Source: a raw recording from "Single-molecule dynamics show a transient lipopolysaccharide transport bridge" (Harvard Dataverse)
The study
The authors film single dye-labelled subunits (LptA, B, C, D or E) of the machine that carries lipopolysaccharide (LPS) from the inner to the outer membrane of bacteria (live Escherichia coli is inferred, not stated). Fast recordings serve for tracking, slower ones for spot lifetimes.

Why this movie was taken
It is one of many lifetime recordings collected to measure how long individual spots persist. Grey is labelled LptC, the inner-membrane-anchored subunit; tag and dye are unknown. Cells are untreated, with no stimulus and no drawn cell outlines. TIRF lights only the side of each cell next to the coverslip. Single panel: 150 consecutive frames, 0.50 s apart, 0 to 74.8 s, the start of a 200 s recording; exposure unknown. The view is a spot-rich 30.7 µm square crop, 0.080 µm per pixel, enlarged 2x, lightly smoothed, with a static background subtracted and fixed contrast (brightest objects saturate). There is no bleach or drift correction. Spots are diffraction-limited and may also vanish by bleaching, blinking or leaving the lit zone; some may be dye on the glass. Brightness and spot counts are not comparable between movies.

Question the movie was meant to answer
How long do individual LptC spots stay visible in one place in untreated cells, and how do they change over time?

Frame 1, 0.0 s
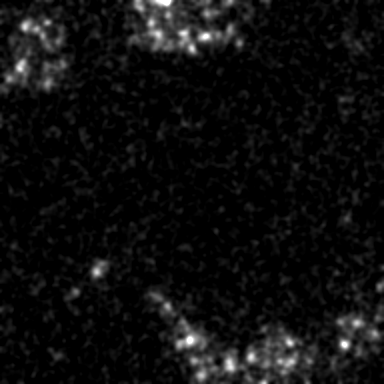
LptC is one part of the bridge that moves LPS across the envelope of Gram-negative bacteria, here probably E. coli. From other work, the ATPase LptB, working with LptF and LptG, extracts LPS from the inner membrane. LptC, anchored there by a single helix, receives it and passes it to LptA, which spans the periplasm and docks on LptD/LptE in the outer membrane. An LptC within a complete bridge should be held nearly still by its outer-membrane partner, whereas an unbridged LptC should diffuse and smear. Spot persistence therefore probes how long LptC stays held, although bleaching, blinking or leaving the lit zone can also end a spot.

At the start, in untreated cells, labelled LptC sits in a few patches separated by nearly empty glass. Patches several micrometres across hold many spots of unequal brightness over a weaker haze, so they probably represent groups of cells rather than single ones. The haze could be mobile or out-of-focus LptC, and the brightest spots several molecules close together. The isolated spots away from the patches may be dye on the glass. One frame cannot show which molecules are held; that needs spots that reappear in place.

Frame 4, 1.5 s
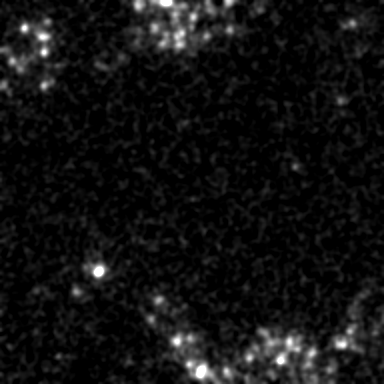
LptC already seems to fall into two behaviours: some molecules stay put while others change place between frames. In the patch nearest the upper-left corner, two spots reappear at nearly the same positions throughout these 1.5 s, as does one in the lower-right patch. That fits LptC held in a bridge, though it is too brief to prove it, since slow diffusion could look similar. Elsewhere the pattern reshuffles: in the lower chain of spots, the brightest one dims within 0.5 s but leaves weaker signal within about 0.5 µm of its place to 1.5 s, while brighter spots appear up to about 1 µm away. For LptC moving in the inner membrane, steps of several tenths of a micrometre per half second are plausible, so this is probably mobile LptC, with blinking or movement of the cell itself also possible.

The isolated spot left of that chain stays in place but becomes brighter and more compact. A second molecule arriving, dye recovery or closer approach to the glass could explain this; dye stuck on the glass remains possible. The patches keep their overall positions.

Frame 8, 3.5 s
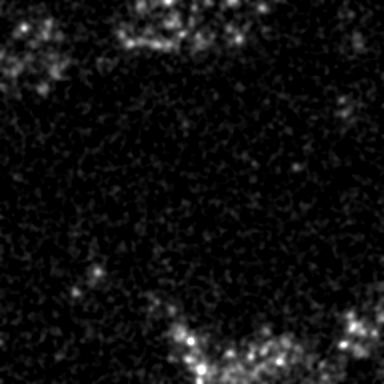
LptC continues to show both behaviours, and a few molecules or clusters have been held since the start. In the upper-left patch, the outermost bright spot is in place in every frame to 3.5 s, and so is the fixed spot in the lower-right patch, whereas the upper-left spot's bright neighbour nearer the patch interior is lost by 2.5 s. In the lower chain, one spot stays within about 0.3 µm from 2.0 to 3.5 s, flares at 3.0 s, then dims. Confinement for several frames is what a bridged LptC should show, while the surrounding reshuffling probably reflects unbridged molecules. In such crowded patches, a one-second hold could also be different molecules passing the same place. Bleaching or blinking could end a spot just as unbridging could.

The isolated spot left of the chain peaks near 2.0 s, then fades in place over successive frames. A single dye should bleach abruptly, so several dyes, or a molecule leaving the lit zone, are likelier; this weakens the idea of one dye stuck on glass. Its fainter neighbour persists.

In the upper central patch, spots line its lower edge for nearly 4 µm, possibly along a rod-shaped cell.

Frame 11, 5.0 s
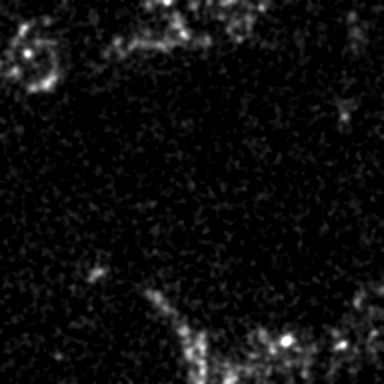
Individual LptC molecules show a range of holding times, and some last longer than a second or two. In the upper-left patch, the outermost spot has been lit near its place in every frame since the start; at 5.0 s it is stretched into the end of an arc. The lower-right patch's fixed spot has likewise been there since the first frame. Each could be one bridged LptC, or successive molecules at one site. Between these patches along the lower edge, a weak spot brightens in place to saturation by 4.5 s and remains. Such a gain suggests several labelled LptC gathering, or membrane moving nearer the glass, more than one dye.

Elsewhere, LptC now traces a narrow line about 4–5 µm long at the chain's upper end, and an arc in the upper-left patch. Mobile LptC spread along rod-shaped cells or their edges could produce these, but one frame of the arc is weak evidence.

Of the isolated pair, the spot farther from the chain fades by 4.5 s; the other remains but elongates.

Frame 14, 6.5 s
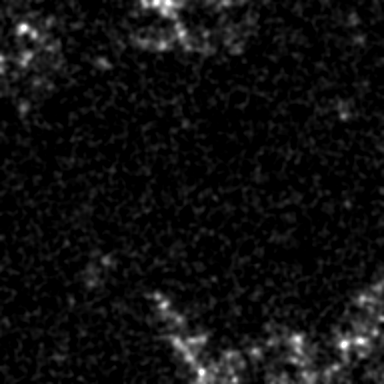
Some LptC molecules stay held well beyond the second or so typical of their neighbours. Near the top of the upper-left patch, the outermost spot, fixed since the start, remains within about 0.2 µm at every time point and ends brighter. The lower-right patch's spot, also there since the first frame, nearly vanishes at 5.5 s but returns bright at the same site and persists to 6.5 s. One bridged LptC whose dye blinks would do this, as would replacement by another molecule, so a dark frame need not mean release.

Other holding is brief: in the upper central patch, a bright spot appears at 5.5 s and loses its place by 6.5 s. The saturated lower-edge spot wanders by roughly 0.4 µm per frame, then is lost, so it was probably only loosely confined.

The upper-left arc breaks up by 5.5 s, favouring a passing arrangement, whereas the chain's line endures while its spots change, supporting mobile LptC along a cell. The isolated spot splits and dims across about 2 µm, arguing against a single glass-stuck dye.

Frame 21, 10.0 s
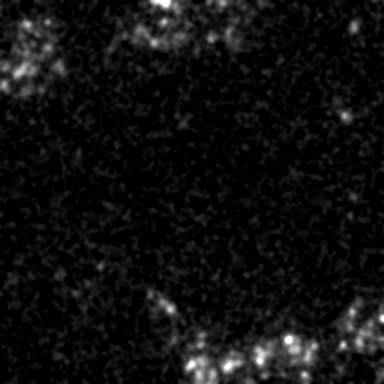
Around a single isolated cell, LptC now looks mobile rather than held. The isolated pair left of the chain, which had dimmed, recovers as an oblique streak roughly 4 µm long at 7.5 s. It concentrates below the middle of that axis at 8.0 s, separates into two spots by 9.0 s, and is nearly lost by 10.0 s. The brightest signal has shifted about 1.3 µm along the axis since 4 s, so the earlier "splitting" was probably LptC redistributing within one rod-shaped cell, with loss by bleaching or the cell lifting from the lit zone.

Held molecules still span a range of durations. In the upper-left patch, the top spot, fixed since the start, holds to 9.5 s and dims by 10.0 s, whereas an interior spot that appears at 7.5 s drifts about 0.5 µm by 10.0 s and elongates at 9.5 s, so it is only loosely confined. Just below the patch, another wanders by several tenths of a micrometre, then is gone by 9.5 s, as bleaching or release would produce. In the upper central patch, one lower-edge site stays lit from 7.0 to 8.5 s. Near the right side, an isolated spot stays in place throughout at fairly steady brightness, as one held molecule or dye on glass would.

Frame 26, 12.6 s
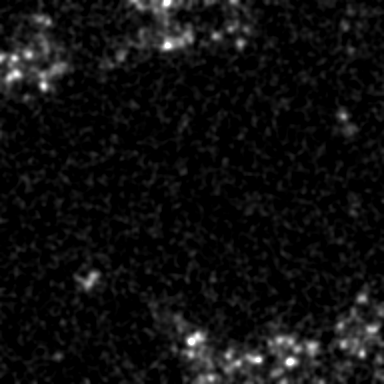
Some LptC stays at one site across the whole interval. Just beyond the chain's lower end, one spot reappears within about 0.2 µm in every frame, saturating at 10.5–11.0 s, then dimming without moving. In the lower-right patch, a new spot switches on in one frame at 10.5 s and stays, near the one fixed since the start. This is what LptC held in a bridge should do, but brightness changes suggest molecules joining or leaving a site, or changing height in the lit zone, so persistence need not be one molecule's lifetime.

In the upper-left patch, the top spot held since the start is gone by 10.5 s. The interior spot is compact at 10.5 s but now about 0.7 µm from where it appeared at 7.5 s, shifted along its cell's axis; it brightens to 11.5 s, then weakens and elongates, so slow movement or successive molecules fit it better than a fixed bridge. Another chain spot flares at 11.5 s but shifts about 0.6 µm by 12.6 s.

The isolated cell left of the chain regains LptC signal as a streak by 11.5 s, then brightens and becomes V-shaped. Bleaching alone therefore cannot explain its earlier loss; mobile LptC or cell rocking fits better. On the right, the isolated spot gains a companion about 1.2 µm away, weakening the dye-on-glass reading.

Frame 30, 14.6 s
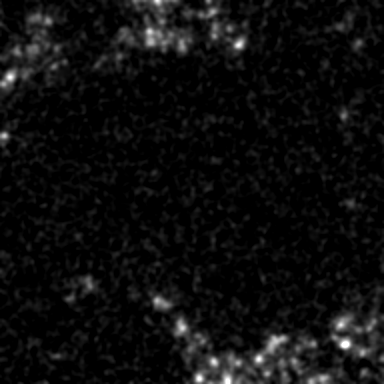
LptC now shows held and smeared states side by side. In the lower-right patch, the spot fixed since the first frame is still at its site and brightens to saturation by 14.6 s; one on the right of the upper central patch also keeps its place, within a few tenths of a micrometre, and brightens. This fits LptC held in a bridge, with a second molecule or closer approach to the glass adding signal. Between the chain and the lower-right patch, a bright spot holds to 13.6 s but is lost by 14.1 s, through release or bleaching.

In the upper-left patch, a compact edge spot becomes the tip of a V at 13.1 s and is then lost, while an oblique streak about 2 µm long beside it lasts to 14.1 s. A roughly parallel streak farther left gives way to a compact spot. Mobile LptC spreading along rod-shaped cells probably makes these shapes.

The isolated cell's signal again spreads into a faint streak, supporting redistribution. Haze at the chain's upper end gives way to two spots, in place for only two frames.

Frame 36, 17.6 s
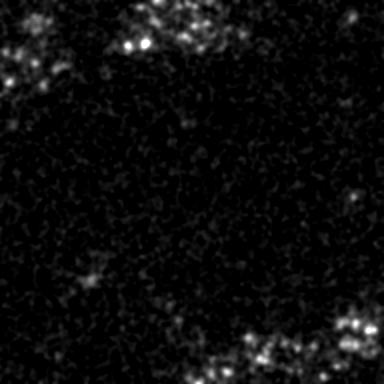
LptC keeps turning over between sites: several held molecules are lost, while new ones settle elsewhere within a second or two. In the upper central patch, the bright spot on the right blurs at 15.1 s and is lost. On the patch's lower edge, one spot stays within about 0.2 µm from 15.6 to 16.6 s, then disappears, while another saturates at 16.1 s and remains at its site to 17.6 s. A companion about 1.4 µm away joins it for the last two frames. Each of these stays in place as bridged LptC should, though bleaching could mimic release.

The lower-right patch holds longer: its spot fixed since the start dims from saturation after 15.6 s but stays at its site, and another, about 2 µm away, is bright from 16.1 s. On the right, the isolated spot is lost after 16.6 s in a single frame, a hold of about 13 s.

Just below the upper-left patch, LptC signal shifts about 1.3 µm from 15.6 to 16.6 s, then fades, as one diffusing molecule, or two in succession, would produce. The chain's upper end nearly empties by 17.6 s, while the isolated cell's signal returns along its oblique axis, then dims, again fitting mobile LptC or cell rocking.

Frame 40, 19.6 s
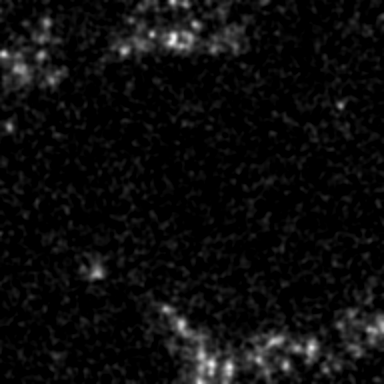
LptC returns quickly along the chain's upper arm. That stretch was nearly empty at 17.6 s, yet by 18.1 s signal about doubles and traces a line 5–6 µm long, which brightens slowly to 19.6 s while its spots change. The emptying was a single-frame dip that followed a deeper low two seconds earlier, and the signal keeps climbing after it. A few mobile molecules entering, or a cell settling nearer the glass, could each do this, so the emptying need not mean release.

Elsewhere, holds end. In the lower-right patch, the spot fixed since the first frame disappears between 18.6 and 19.6 s, about 19 s in all, through release or bleaching. In the upper central patch, the saturated lower-edge spot remains in place to 18.6 s, about 2.5 s in all, while its companion is lost by 18.1 s. Between the chain and the lower-right patch, a spot saturates at 18.1 s and is replaced by haze at 18.6 s.

In the isolated cell, LptC forms a compact spot that stays within about 0.3 µm from 18.1 to 19.1 s, then broadens, so LptC there can also be briefly held, qualifying the earlier purely mobile reading. On the right, a spot in a second isolated patch disappears after 18.6 s, while in the upper one LptC reappears at 19.1 s about 0.9 µm from the site lost after 16.6 s.

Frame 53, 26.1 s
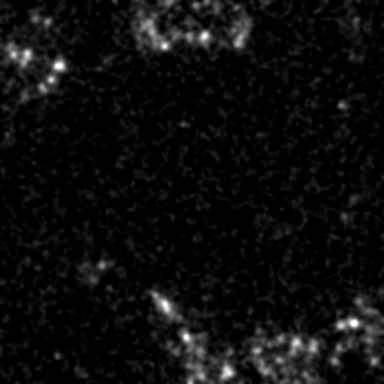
LptC now shows several long holds beside sites that only recur. In the lower-right patch, a spot switches on in one frame at 20.6 s and stays, close to the spot that switched on at 10.5 s, which is still fixed. On the upper-left patch's top edge, a fainter spot has not moved since the start. Steady brightness at one place is what bridged LptC should give, although dye on the glass beneath could look alike.

Along the inner edge of the upper-left patch, signal instead fluctuates within about 0.3 µm of one site: it is present at 19.6–20.6 s, weak at 21.6 s, saturated at 23.1 s, hazy at 25.1 s, then one of three spots in a row about 2 µm long. The row probably follows one cell. The site could host one bridged, blinking LptC or successive molecules, so neither its recurrence nor its gaps measure one lifetime.

In the upper central patch, a lower-edge spot is in place at 21.6 and 23.1 s but gone by 24.1 s, through release or bleaching. In the isolated cell, LptC alternates between compact spots (20.6 and 25.1 s, about 0.6 µm apart) and faint haze, supporting brief holding amid movement or rocking. The chain's upper end stays lit.

On the right, the spot that appeared at 19.1 s stays fixed through 26.1 s, about 0.9 µm from the earlier site in the same patch. Successive holds at two places in one narrow cell fit this better than one glass-bound dye.

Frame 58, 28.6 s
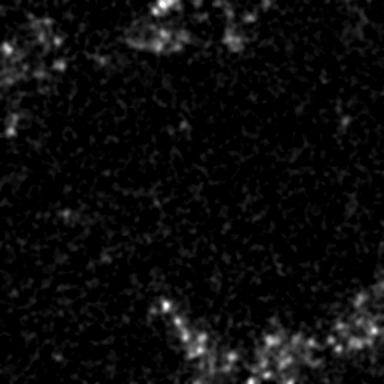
Held LptC persists through this interval in several patches, while one site goes dark and comes back. Along the inner edge of the upper-left patch, the upper end of the three-spot row, about 1.3 µm from the site that fluctuated earlier, is lit at 26.6 s, lacks a spot from 27.1 to 28.1 s, then returns within about 0.1 µm at 28.6 s. Blinking of one bridged LptC, or a successor at the same site, would do this, so the gap need not be release. A neighbour in its row stays put to 27.6 s, then shifts about 0.5 µm and is lost. Below the patch, another spot settles and stays near its place from 27.1 s. In the lower-right patch, the two spots that switched on at 10.5 and 20.6 s both remain fixed.

At the chain's upper end, LptC keeps one site, apart from a dimmer, displaced signal at 28.1 s, while the rest of its line reshuffles. The isolated cell fades almost completely, so its LptC has bleached or left the lit zone.

On the right, the isolated spot is lost after 27.1 s, having held about 8 s, and another appears about 1.7 µm along the same narrow patch by 27.6 s, weakening the single glass-bound dye reading.

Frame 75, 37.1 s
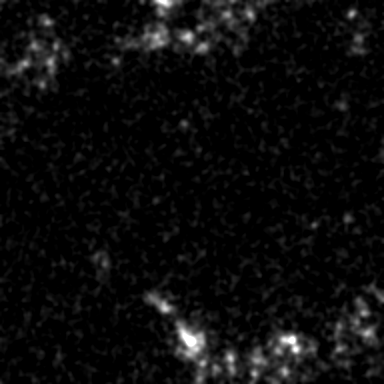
LptC stays at a few sites through much of this interval while nearby molecules turn over. In the lower chain, one site is lit at nearly every time from 28.6 to 35.6 s, within about 0.2 µm; at 37.1 s a saturated streak covers it and extends alongside. In the part of the lower-right group nearest the chain, a spot switches on in a single frame at 30.6 s and remains equally fixed and bright to 37.1 s. Such confinement with an abrupt start fits LptC arriving and being held in a bridge, but the chain streak probably contains several molecules, and replacement cannot be excluded.

Along the upper-left patch's inner edge, LptC instead seems to travel: from 29.1 to 31.6 s a bright spot steps about 2 µm down the cell through intermediate positions, and later both ends of that path are lit at times. This is probably a molecule moving along one rod, at just under 1 µm/s, though separate blinking molecules could mimic it. Below the patch, signal about 1.4 µm from the spot seen at 28.6 s comes and goes, as mobile LptC, blinking molecules or cell rocking could cause.

The isolated cell regains faint LptC signal by 31.6 s and a compact spot at 34.1 s, so its earlier fading was not complete, permanent bleaching.

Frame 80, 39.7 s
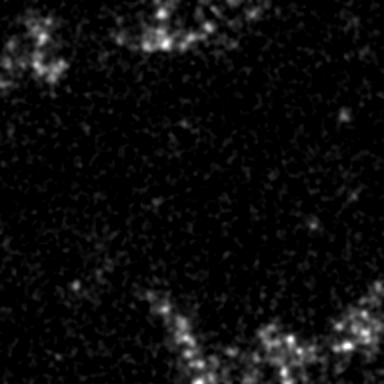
LptC molecules lying only a few micrometres apart now differ clearly in mobility. In the part of the lower-right group nearest the chain, one spot, fixed since 30.6 s, stays within about 0.2 µm throughout, as LptC held in a bridge should. About 4–5 µm away, signal that is bright from 38.7 s shifts roughly 0.3 µm per frame in one direction, while a weaker spot stays at its starting place, where one has been held since 20.6 s. The fixed spots rule out whole-field drift, so this is probably a second LptC moving away beside a held one, or successive molecules.

In the chain, the saturated streak thins by 38.2 s into a line about 8 µm long, probably cells end to end. The earlier long-lived site stays lit within a few tenths of a micrometre, so that hold, or reoccupation of the site, continues.

In the isolated cell, LptC signal shifts about 3 µm along the oblique axis, with both positions lit at 38.7 s. It then remains as a compact spot, which fits redistribution or rocking followed by brief holding, though separate molecules could do the same.

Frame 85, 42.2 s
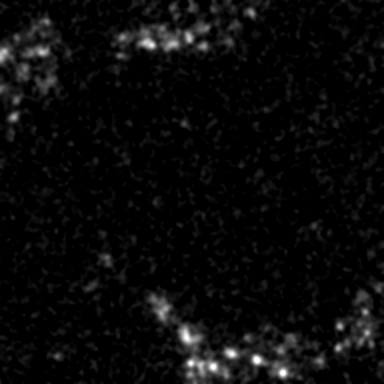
LptC stays confined at several closely spaced sites in the lower-right group while brighter molecules among them come and go. The held spot nearest the chain, on since 30.6 s, is still bright at 40.7 s and drops within one frame at 41.2 s to a weak, displaced remnant. A hold of about 10 s with an abrupt start and end is what one arriving and departing, or bleaching, molecule or small complex should show. About 3 µm away, another site is lit from 40.7 to 42.2 s, dipping at 41.7 s.

The previously shifting signal pauses to 40.7 s, then is lost, leaving the spot held since 20.6 s about 0.8 µm nearer the chain, which flares at 41.2 s; so these are two LptC sites rather than one further step. The neighbour that switched on at 10.5 s also stays within about 0.2 µm throughout, consistent with LptC bridged for tens of seconds.

LptC in the chain briefly sharpens into a continuous line at 40.7 s, then breaks up around a persistent mid-chain site. In the isolated cell, the compact spot gives way to faint signal along the oblique axis, again favouring mobile LptC or rocking.

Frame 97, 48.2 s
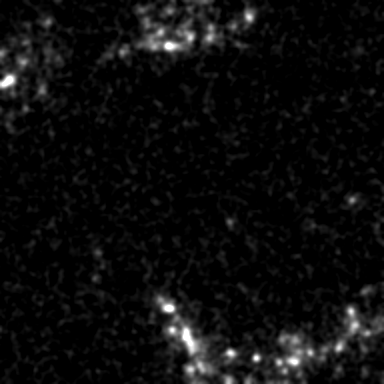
LptC in the chain is now held at two sites about 2.7 µm apart while the signal between them keeps changing. At the upper end, a spot resolves from haze by 43.2 s and stays within about 0.2 µm to 48.2 s, saturating over the last second. The mid-chain site also stays lit within about 0.4 µm, though it alternates between compact, hazy and elongated forms. Bridged LptC would stay confined like this, but late brightening implies added molecules or closer approach to the glass, so neither hold is clearly one molecule's lifetime.

The lower-right patch gives a cleaner ending. The spot that switched on at 10.5 s vanishes in one frame after 47.2 s, having kept its place and a fairly steady brightness for about 37 s, as one held molecule, or a tight complex, that bleached or let go would. Out on the empty glass, a faint fixed spot present since the start also disappears in one step after 45.2 s, so dye in this light can last for tens of seconds.

Between the chain and the lower-right group, another site is visible at every sampled second. Its neighbour about 2 µm away is clear at 42.2, 45.2 and 48.2 s but displaced or weak in between, as blinking or replacement could produce. In the isolated cell, signal disperses, then returns at 45.2–46.2 s as two fixed spots, before fading, which favours recurrent brief holding or blinking.

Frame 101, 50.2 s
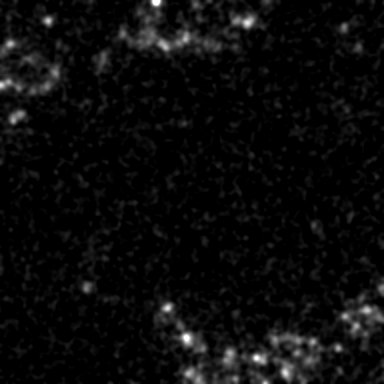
LptC at the chain's two held sites outlasts the molecules around it. In consecutive frames, both stay within about 0.2 µm; the upper site, clear by 43.2 s, has now been lit for about 7 s. The mid-chain streak contracts to a compact spot by 48.7 s, so mobile or briefly held LptC probably left and exposed a confined molecule or cluster, as expected for a bridge. A spot between the two brightens for about a second, then fades nearly in place. The upper site keeps a nearly level brightness, as a fixed number of dyes held at one place would.

In the upper-left patch, the top-edge spot that has been in place since the start brightens at 49.7 s, about 50 s into its hold, while LptC below it outlines a loop 4–5 µm wide for two frames. That is too broad for one normal-width E. coli, so it probably follows the envelopes of adjoining cells.

In the isolated cell, dispersed signal gives way to a compact spot at 50.2 s, which is too brief to call held.

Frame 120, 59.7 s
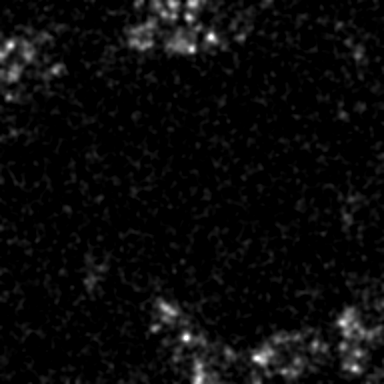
Several of the longest LptC holds end here, while the mid-chain site persists. On the upper-left patch's top edge, the spot fixed since the start fades over about two seconds and is gone by 53 s, and in the lower-right patch the spot held since 20.6 s vanishes in one frame after 52.2 s. A faint spot on the empty glass, also there since the start, is lost near 50.7 s. Loss of glass-lying spots at similar ages means bleaching could have ended the cell-associated holds as well as release.

The mid-chain spot is present within about 0.2 µm at every sampled time, though dimmer at 58.2 s. The upper chain spot stays in place and saturates by 55.2 s, then drops over the next second to a streak and haze; a streak covers the area again at 59.7 s. Release would leave mobile LptC like this, but bleaching, or the cell shifting in the lit zone, could also do so.

In the lower-right group, one spot is clear by 53.2 s, saturates in place at 56.7 s, shifts about 0.3 µm as it dims, and is lost by 59.7 s; its rise suggests added molecules, so these roughly 5 s need not be one molecule's residence.

The isolated cell's two sites, about 2 µm apart, are both lit at 53.2 and 55.2 s but merge into one patch between, so confinement there is brief. The upper-left loop is gone by 51.7 s.

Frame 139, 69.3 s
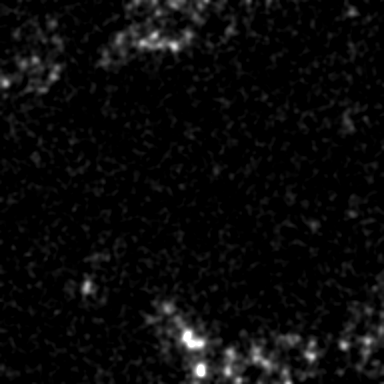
LptC at the mid-chain site remains confined while other molecules gather beside it. A spot stays within about 0.3 µm of that site at every sampled time, as bridged LptC should, but it has close company by 64.3 s. Two spots about 1 µm apart at 66.3 s become one elongated saturated spot at 67.8 s, then a bent shape. Several LptC molecules, or rapid replacement, are therefore likelier than one lasting hold.

The upper chain site also returns: it is lit at 61.2 s, hazy by 62.8–64.3 s, and bright within about 0.1 µm of its earlier place at 66.3 s. It shifts about 0.3 µm and then dims. Its earlier loss was therefore not lasting; blinking, a successor at the same site or cell rocking could explain this.

In the isolated cell, LptC forms an oblique streak, contracts to a compact spot by 66.3 s, fades, and reappears about 0.7 µm away, fitting mobile LptC with brief confinement. Along the upper central patch's lower edge, a saturated spot at 67.8 s gives way to a row of spots, so LptC there keeps turning over.

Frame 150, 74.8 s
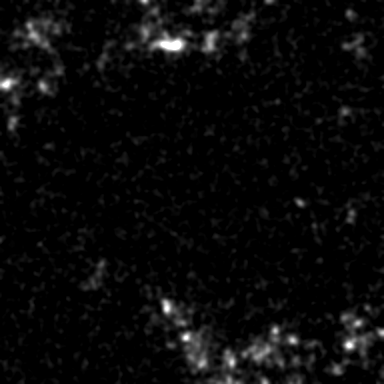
LptC at the mid-chain site outlasts the cluster that gathered around it. The neighbouring spots about 1 and 3 µm away are lost by 70.3 s, whereas the site itself is lit within about 0.3 µm at every sampled time. It is saturated to 71.3 s, stretched into a streak along the chain until 72.8 s, then compact but dimmer. This fits LptC held in a bridge, with mobile molecules passing or briefly joining it, although successors at one site remain possible. The upper chain site also stays in place and re-brightens by 74.8 s.

Along the upper central patch's lower edge, LptC goes from haze at 72.3 s to a saturated line about 2 µm long by 74.8 s. That suggests several molecules, or a cell edge settling nearer the glass.

In the isolated cell, the compact spot disperses into a faint oblique streak, again favouring mobility or rocking.

Across these 75 s, LptC shows two scales of persistence: most spots are gone within a second or so, whereas about two dozen sites in the patches stay lit for 10 s or more. Bleaching and replacement still keep these from being bridge lifetimes.

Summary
LptC sits in the inner membrane. From other work, LptB powers LPS extraction by LptF and LptG; LptC, whose helix sits in their gate (PMC6744409), receives the LPS and passes it to LptA, whose bridge docks on LptD/LptE in the outer membrane. Bridged LptC should stay nearly still, while unbridged LptC should diffuse.

Both behaviours appear in these untreated cells from the first frames. Most signal reshuffles within a second, smearing into streaks or moving along rod-shaped cells (about 2 µm along one cell at 29.1–31.6 s). Against this, a minority of spots keep one place for tens of seconds: one on the upper-left patch's top edge from 0 to about 52 s, and three in the lower-right patch from 0 to 19 s, 10.5 to 47 s and 20.6 to 52 s. The mid-chain site is lit almost throughout from 24 to 74.8 s. Some holds start and stop within one frame; others brighten, dim or gain neighbours. The isolated cell fades and recovers, so loss of signal is not always bleaching. The patches remain populated at 74.8 s, though their total signal falls by about 20–40%, probably mainly through bleaching.

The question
This movie answers it partly. Persistence has a short part and a long tail. Short reappearances are mostly uninformative: scrambling the frame order still yields about 70% of the two-frame and 40% of the three-frame coincidences, but almost none of the gap-free runs of ten frames or more. Allowing gaps of up to 1 s, 28 tracks lasting at least 10 s lie in the patches, against 5–8 in scrambled order. The fraction of spots lasting three frames or more is similar in each third of the movie (about 8–9%), so I see no trend in persistence. The clearest holds are 10.5–47 s and 20.6–52 s (lower-right patch) and 30.6–41 s (nearer the chain), each with an abrupt start and end. Bleaching, blinking, replacement, crowding and cell movement prevent reading these as bridge lifetimes; that needs many movies and varied frame intervals at fixed exposure.

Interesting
1. Long-held spots concentrate where cells are: 28 in about 210 µm² of patches, against 5 in about 730 µm² outside. Dye on bare glass at that outside density would give one or two, so most are probably LptC in cells. Confidence is moderate, because dye may stick differently beneath cells. Bridging is one cause; in E. coli, TonB is also confined in the inner membrane, within about 0.27 µm (PMC5147803). Two-colour imaging with LptD, or disrupting the LptC–LptA contact, would test it.

2. The chain's upper arm nearly empties at 17.6 s and doubles in signal within 0.5 s, then keeps climbing. A cell settling toward the glass would make holds seem shorter, but a few mobile molecules could do the same. Confidence in rocking is low; a membrane dye would test it.

3. Two faint spots on the empty glass, fixed from the first frame, disappear near 45.5 and 50.7 s. If they carry the same dye, bleaching takes tens of seconds in this light, so it cannot explain most 1–2 s losses, but could end the longest holds. Confidence is moderate, since only a few such spots exist; a cell-free dye control would test it.

